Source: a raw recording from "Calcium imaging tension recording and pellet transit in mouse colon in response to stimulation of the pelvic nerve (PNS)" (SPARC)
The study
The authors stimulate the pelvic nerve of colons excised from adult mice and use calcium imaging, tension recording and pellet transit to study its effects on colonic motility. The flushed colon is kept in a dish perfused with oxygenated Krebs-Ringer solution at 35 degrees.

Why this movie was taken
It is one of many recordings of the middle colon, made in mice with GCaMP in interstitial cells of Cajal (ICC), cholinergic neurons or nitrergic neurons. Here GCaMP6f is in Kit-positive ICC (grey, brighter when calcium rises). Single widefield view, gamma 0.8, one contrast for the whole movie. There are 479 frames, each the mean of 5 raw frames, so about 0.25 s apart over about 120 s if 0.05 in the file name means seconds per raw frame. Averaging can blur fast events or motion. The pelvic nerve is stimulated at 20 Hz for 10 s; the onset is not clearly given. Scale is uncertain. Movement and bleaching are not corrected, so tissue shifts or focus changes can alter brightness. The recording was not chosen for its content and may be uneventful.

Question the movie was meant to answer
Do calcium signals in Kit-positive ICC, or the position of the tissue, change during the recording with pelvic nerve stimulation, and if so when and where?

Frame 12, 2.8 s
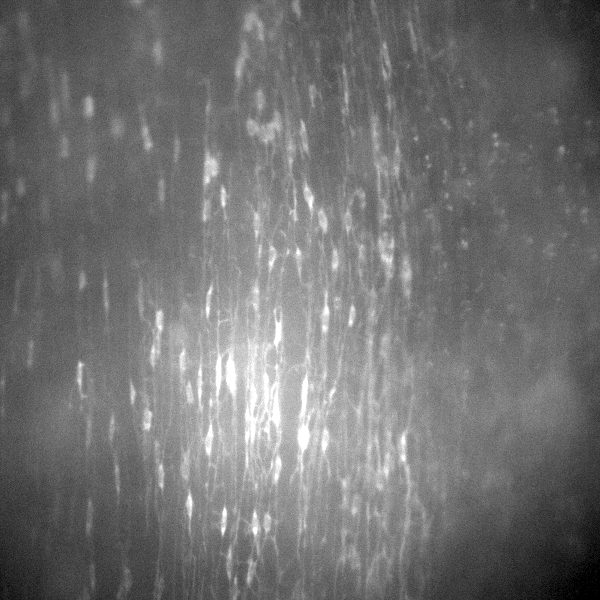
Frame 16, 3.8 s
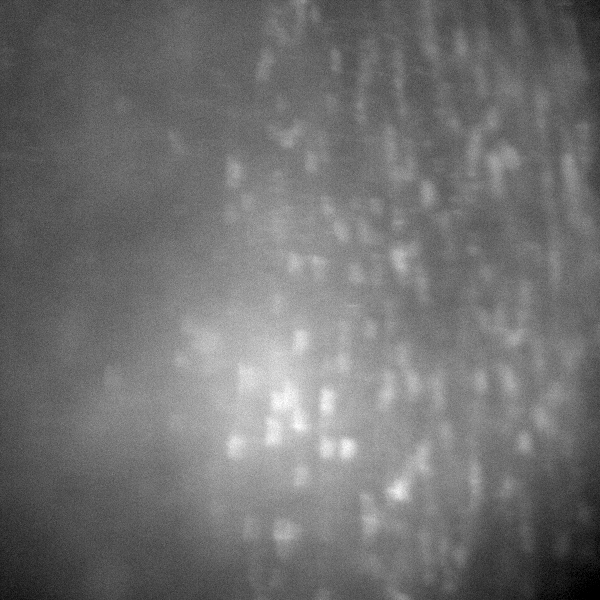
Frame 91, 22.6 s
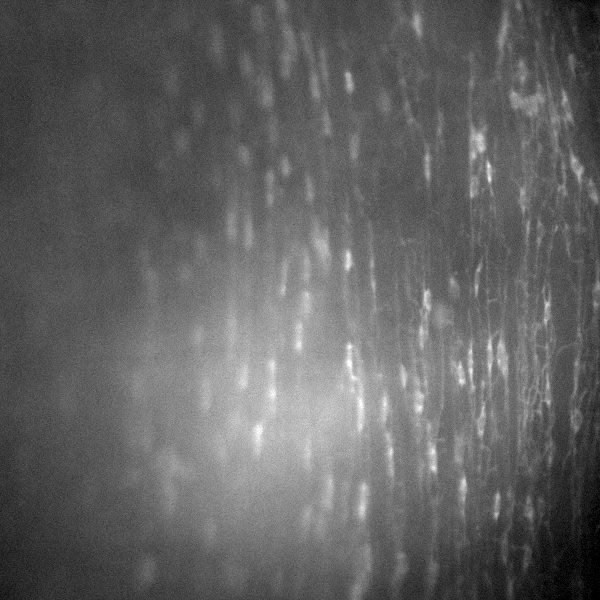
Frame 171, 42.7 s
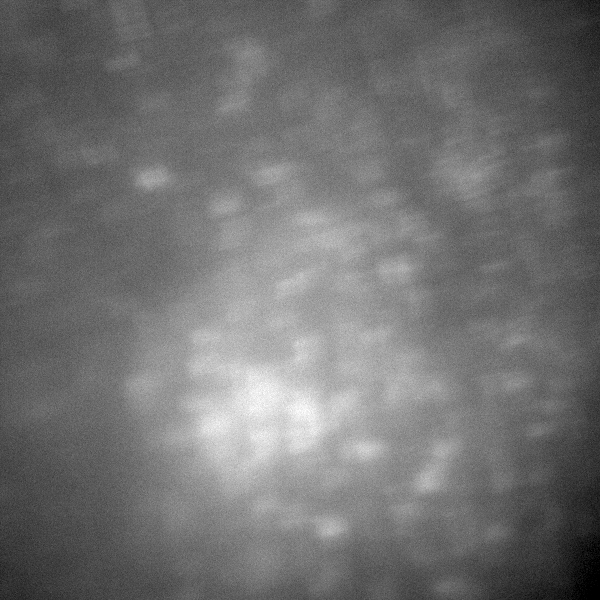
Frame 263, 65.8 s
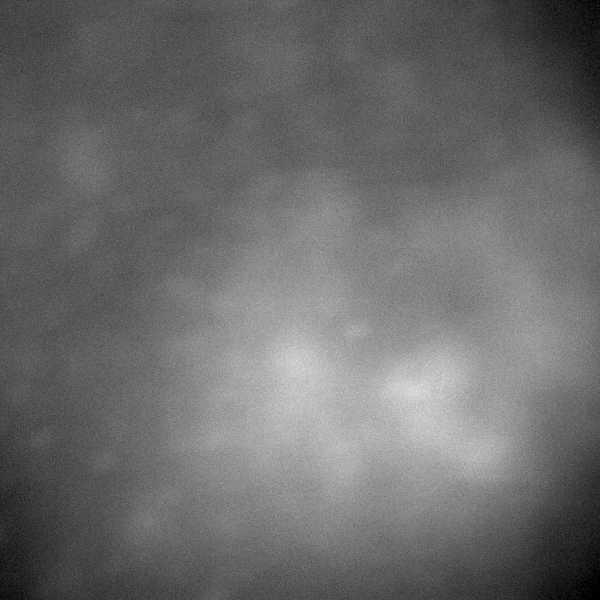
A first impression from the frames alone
ICC calcium waves reverse direction after the largest wall movement. Seen: until about 31 s, each resolvable wave runs across the cells' long axis from the same side in about 2 s. Near 44-45 s and from 47.7 s, the side that used to light last fires first. At 47.9 s its rows and processes are lit behind a straight edge facing the usual starting side, and crossing takes about 1 s. Inference: the dominant pacemaker site moved to the other side of the field, and conduction or distributed excitability increased. Nerve input through myenteric neurons or stretch from the movement could do this. Pelvic nerve drive that re-routes pacemaker waves instead of simply raising or silencing ICC calcium would be an unexpected effect. The cause is open: the onset is unmarked and the imaged tissue has shifted.

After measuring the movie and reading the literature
Colon pacemaker waves briefly reverse, then nearly synchronise
In one mouse colon recording made with pelvic nerve stimulation, calcium waves in pacemaker cells that had all swept left to right (8 of 8) swept right to left for two clearly measured beats after a period of wall movement, then lit the view almost at once for about 40 s; whether the nerve caused this is untested.

Tests that would settle the cause are missing: there is no stimulus log, sham recording, nerve blocker or view containing both possible start sites. What follows is a description of order in one recording, with a partial parallel in a second.

Interstitial cells of Cajal pace the gut wall by rhythmic calcium waves. Here waves recur about every 4 s, close to the rate reported for mouse colon submucosal ICC; the layer imaged is not identified. Before 31 s, 8 of 8 waves enter from the left, and seven clean ones cross 600 pixels in 2.1-2.8 s. The wall then jerks and the picture blurs until about 44 s. Waves at 36 and 40 s are still left-first. At 47.9 s the front runs right to left in about 1 s, with a straight edge; the 51.5 s wave does so more weakly. The 44 s wave looks right-first at the edge but fits poorly. The next ten well-fitted waves are nearly synchronous. Late on, 2 of 4 usable waves are clearly left-first again.

So reversal is real but brief; loss of delay is the longer effect. Landmark cells show that much of the same tissue stays in view, and order measured from the landmark flips, although the match during the reversed wave is weak and that front is partly oblique. An earlier 265-pixel shift did not change order. Averaging to 0.25 s cannot create the flip, but it leaves the sign of most later waves uncertain.

Other movies limit the claim. Clear reversal beginning after the event repeats in 0 of 3 other ICC movies. In 1 of 3 (0207_023) a delay of about 2 s falls to about zero and recovers, while the interval shortens from 9.5 to 6.3 s. In 0520_007 order reverses before any event, so direction can wander alone, as coupled-oscillator models predict. In 0518_009 usable waves stay left-first until after 76 s. A clear movement onset at 31-35 s appears in 4 of 6 movies, which suggests but does not show a shared stimulus time.

My best reading, at 45%, is a transient re-phasing linked to the motor response; spontaneous drift is close behind. A moved pacemaker is unproven. Vagus stimulation reversed gastric slow waves in two of six rats, and rat colonic ripples often run backwards for 30-60 s after a large contraction. This is at most a new case of a known kind.

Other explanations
1) Spontaneous phase drift of weakly coupled pacemakers, coincident with the event: 35%. For: 0520_007 reverses without the event; only 2 clear reversed waves; 0 of 3 movies repeat the reversal. Against: seven flat waves before, and a similar course in 0207_023.
2) Stretch or contraction as the cause: part of the best reading, not separable. For: blur and movement fill the interval before the change. Untested.
3) Tissue shift, focus or a different patch: 8%. Against: the landmark moved about 265 px between frames 12 and 91, then back to 317 px by frame 106, without change of order; puncta stay nearly still while fronts cross. For: weak matches at frames 184-197.
4) A front arriving obliquely or from another layer, or scattered light making waves look synchronous: 12%. For: y lag +0.73 s at 47.9 s, widefield view, changing focus. Against: frames 365-367 show sharp cells lighting across the field within about 0.5 s.
5) Sampling alias of a 2 s lag in a 4 s cycle: very unlikely; fronts are continuous over successive frames.
Averaging: each frame is the mean of 5 raw frames (0.25 s). It cannot turn +2.3 s into -1.0 s, but it cannot resolve lags below about 0.25 s, so the sign of most 55-95 s waves is uncertain. One display contrast per movie affects amplitude, not order. The excerpt is one 120 s recording with one event, so n = 1 for the reversal.

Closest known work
Nearest, opened: PMC12163215, rat cervical vagus stimulation with gastric slow-wave mapping. Direction began to change one cycle after onset and was reversed by the fourth cycle (complete in 2 of 6 animals), with a speed-up and a return over about 34 s. SAME: transient reversal of pacemaker waves around autonomic nerve stimulation, with recovery. DIFFERS: stomach, vagus, in vivo electrodes, many stimulation segments and sham.
PMC3618275 (opened): rat colon ripples at slow-wave rate travel either way, most often retrograde for 30-60 s after a long-distance contraction; direction changes often with L-NNA. SAME: colon, reversal after a large contraction. DIFFERS: rat, diameter maps, no pelvic stimulation, no ICC imaging.
PMC7806270 (opened at passages): mouse colon ICC-SM calcium waves near 15 per min. SAME: reporter and rate. DIFFERS: isolated submucosal or muscle preparations of proximal colon; passages read do not report nerve-evoked reversal.
PMC4740389 (opened at passages): coupled-oscillator model in which phase waves change direction; supports the spontaneous rival.
PMC9837477 (not opened; abstract opening only): sympathetic stimulation of guinea-pig colon.
LEFT AS NEW: only a cell-resolved calcium view of such a change in mouse colon ICC in a pelvic nerve recording.

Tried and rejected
Phase detection on the field mean missed or doubled waves; refitted by path tracking. Matching from frame 12 failed at frames 197 and 199 (0.28); frames 184 and 197 match frame 370 only at 0.49 and 0.42. Jitter did not mark a stimulus in the main movie, 0518_009 or 0520_007. Fits with residual above about 0.35 s were not used, which drops waves at 34.1, 44.7, 75.1, 99.7 and 111.2 s in the main movie. My earlier statement that large movement starts at 31-37 s in all six movies was too wide; it is clear in four. My earlier statement that the order changes at the jerk was too strong.

